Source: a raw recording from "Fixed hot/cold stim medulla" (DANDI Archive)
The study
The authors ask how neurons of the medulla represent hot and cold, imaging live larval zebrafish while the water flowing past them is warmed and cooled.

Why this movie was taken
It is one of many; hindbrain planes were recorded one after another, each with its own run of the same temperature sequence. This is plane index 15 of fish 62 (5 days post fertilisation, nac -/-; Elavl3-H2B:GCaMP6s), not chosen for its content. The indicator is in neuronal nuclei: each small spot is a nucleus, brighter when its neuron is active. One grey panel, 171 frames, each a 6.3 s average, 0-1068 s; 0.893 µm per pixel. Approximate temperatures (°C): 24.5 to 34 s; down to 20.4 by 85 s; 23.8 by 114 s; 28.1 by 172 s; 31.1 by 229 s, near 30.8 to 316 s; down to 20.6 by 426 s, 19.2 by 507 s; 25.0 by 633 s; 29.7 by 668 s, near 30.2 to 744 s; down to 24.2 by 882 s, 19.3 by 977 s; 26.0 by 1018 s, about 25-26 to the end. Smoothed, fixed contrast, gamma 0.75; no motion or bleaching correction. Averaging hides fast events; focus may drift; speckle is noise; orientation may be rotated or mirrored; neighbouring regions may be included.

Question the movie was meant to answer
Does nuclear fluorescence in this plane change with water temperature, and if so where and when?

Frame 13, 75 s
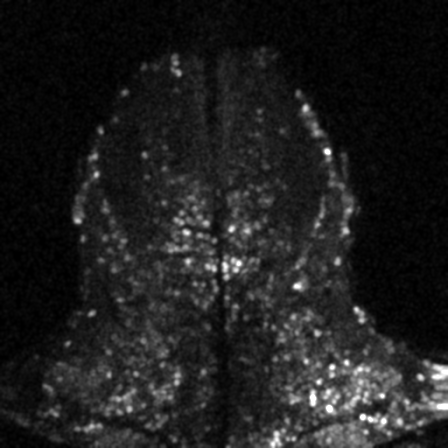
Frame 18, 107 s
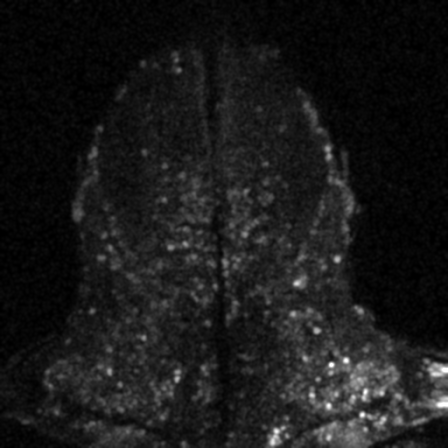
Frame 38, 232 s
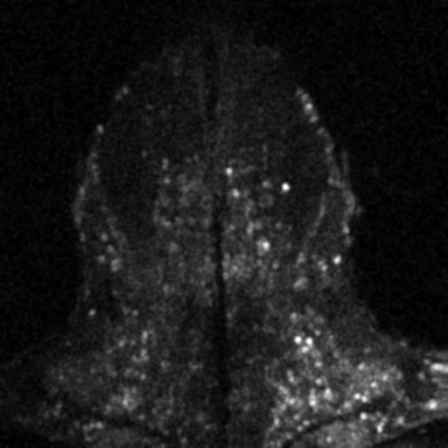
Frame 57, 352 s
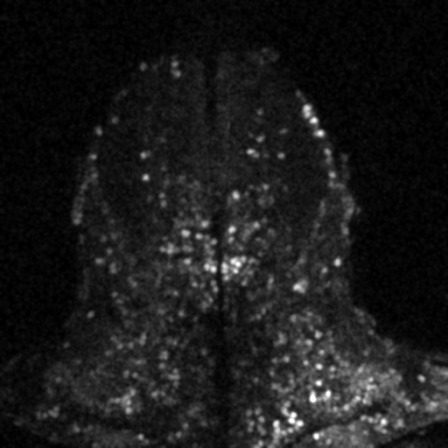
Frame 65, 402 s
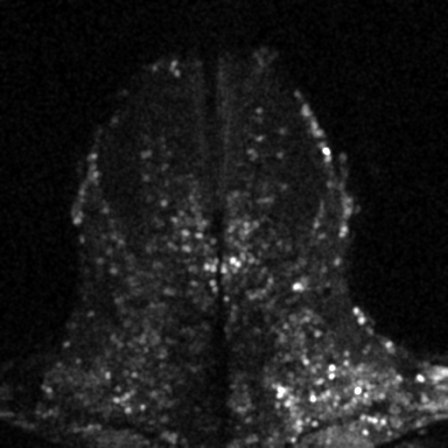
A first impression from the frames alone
Flared-part activity may require water that is both cold and still falling steeply, and ends when steep cooling ends. Seen: the flared parts rise late in each cooling (75-88 s, 421-440 s, 917-980 s), not during the earlier steep fall from about 31 to 24 °C (316-396 s). Using the listed temperatures, the offsets follow the end of steep cooling. The first signal is lost soon after 85 s. The second is lost by 459 s, after the fall slows from about 0.09 to 0.02 °C/s at 426 s although the water keeps cooling. The third lasts about a minute while cooling continues at about 0.05 °C/s to 977 s. Inference: a gate of low temperature multiplied by falling rate would explain the short second and long third response without variable adaptation. The notes left that difference open. Bilateral symmetry and a nearly constant surrounding pattern in the second transient favour activity over focus.

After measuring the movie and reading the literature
Cold-driven hindbrain activity outlasts steep cooling
Many nuclei on both sides of a larval zebrafish's anterior hindbrain brighten when water becomes cold, fade only partly while it stays cold and stop when it rewarms, so they do not need water that is still falling steeply, although whether they adapt to cold or retain a slowly fading signal of cooling is not settled.

The tests that would settle cause cannot be run here: a true cold hold, different cooling rates to one end temperature, a calcium-insensitive label and tail recording. What follows concerns timing.

Both flared groups of nuclei brighten late in each of three coolings in plane 15, half-rising near 22 °C, with little response to the equally steep fall from 31 to 24 °C. Across five comparable movies from two fish, 197 of 379 flare nuclei respond in both later coolings; 32 of these 197 also exceed a third of their peak during steep cooling in warm water. The response is not special to the flares: 680 of 1960 other nuclei pass too.

The claim that activity ends with steep cooling fails. The second response peaks when the steep fall ends, and 139 of 197 nuclei remain elevated at 480-503 s. The third lasts until rewarming. The first cannot discriminate, because rewarming followed at once. The reader's 0.05 °C/s for the third tail is 0.026 by the listed temperatures. In planes 14, 13 and 9 the third tail is flatter than the second, yet persistence shows no consistent loss: higher in 4 of 6 side-traces and 58 of 112 nuclei. This counts against a strict gate but is near chance and does not itself support adaptation.

My reading, about 60%, is cold-driven activity that partly adapts. Signals fade more slowly in held cold than after the first rewarming in 10 of 10 side-traces, and than after the third in 9 of 10. With smoothing limited to 10 s, adaptation beats the gate by BIC in 10 of 10 and on held-out coolings in 7 of 10; with free smoothing this falls to 6 and rises to 8 of 10. In fish 73 a gate plus tonic cold fits best, and in plane 14 a drop from recent temperature does. Adaptation does not explain the longer third tail, fish 73 starts near 25-28 °C, and fish 71 contradicts a fixed threshold.

Averaging over 6.3 s blurs times by about a frame and hides bursts, but cannot produce responses lasting 30 s or more. No excerpting is involved. Two-photon planes are single, without projection. A temperature-linked image shift could alter brightness, but both sides and neighbouring planes rise alike. Cold brightens neuropil by 15-20%, enough for much of the group-mean residue though not for nuclear changes of 0.5 dF/F or more.

The nearest paper opened, PMC9358291, shows phasic and steady cold firing in fly neurons. Only the site and slow ramp are left as new. No source paper was found.

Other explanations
Probabilities of the tuning readings: adapting cold 60%; leaky or tonic-assisted cold x rate gate 22%; drop from recent temperature 8%; static cold 3%; image artefact 4%; none of these 3%.
Strict gate (needs steep fall, ends with it): excluded in this form by 4 of 4 comparable other movies plus the main one. Leaky gate: for, good fits (R2 0.61-0.81); against, it needs 15-22 s smoothing in fish 62 and 26-54 s in fish 73, longer than most rewarming offsets. Slope alone would leave about 19% of peak in the drift of plane 15; side-trace residue is 23-58%, 10 of 10 above this, though smoothing and temperature-dependent brightness shrink the gap.
Drop from a slow reference: R2 to 0.83 in plane 14 left with the best held-out score there (0.56) and best in 14 right (0.37); but poor held-out elsewhere, including negative.
Static cold: fade in 142 of 197 nuclei argues against.
Focus/motion: y-shift correlates with flare signal (-0.32 to -0.43 in planes 13-15, -0.76 in fish 73) and pattern correlation between peak and later states is only 0.53-0.89 in the right flare of planes 15, 14, 13 and 9 apart from 0.42 in plane 13. Against: both sides rise together (L-R r 0.88-0.95), planes 13-15 change alike, and second and third peaks recruit similar nuclei (r 0.59-0.94).
Brightness change with temperature: neuropil rises about 15-20% when cold, so it could supply much of the ROI-mean residue (0.13-0.27 in fish 62); it cannot supply nuclear residue of roughly 0.5 dF/F or more in many groups.
Motor or arousal activity triggered by cold can coexist with any tuning, about 20%; frame-jump size gave no positive link (r -0.14 to -0.30), but is a weak proxy.

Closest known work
PMC9358291 (passages opened) is nearest: Drosophila larval CIII cold neurons fire a peak on fast cooling, relax to steady firing that grows with cold, and are suppressed on warming. Same: phasic then sustained cold response with warming offset. Differs: fly sensory neurons, spikes, steps of 2-6 °C/s; -0.1 °C/s ramps gave no distinct peak there. Left as new: only the place (dense bilateral hindbrain nuclei in larval zebrafish) and the slow ramp, in two fish.
PMC10624821 (passages opened): fly central neurons with rate-tracking ON transients independent of absolute temperature; some third-order cells fire more steadily in cold.
PMC13171105 (one passage opened): mouse cold-selective lamina I neurons; only a remark that Trpm8 afferents are likely to adapt was read.
PMC8456632 (only reference-list passages opened): zebrafish behaviour across temperatures; it cites zebrafish heat-perception papers (2015, 2018), which were not read.
PMC8687733 (abstract only): rat dorsal-horn neurons driven by hot and cold.

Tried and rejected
Temperature alone and rate alone fitted worse than cold x rate in most traces; exceptions for temperature alone include plane 9 right (0.65 vs 0.61). Drop from a slow reference was mixed, best in plane 14. Motion was checked by registration, pattern correlation and frame jumps, with a remaining temperature-linked shift. Positive control: lateral edge and caudal region of the main movie rise during the warm steep fall (316-396 s) while the flares stay nearly flat. Region control: nuclei outside the flares also pass the cold test (680/1960), so flare specificity is rejected. Wilcoxon p=0.02 for third versus second persistence over 10 side-traces is not relied on, because sides and planes are not independent and the nucleus count is near even. Third-rewarming fits failed in some traces (152, 39, 40 s). Fish 71 excluded from model tests, but its contrary timing is reported.

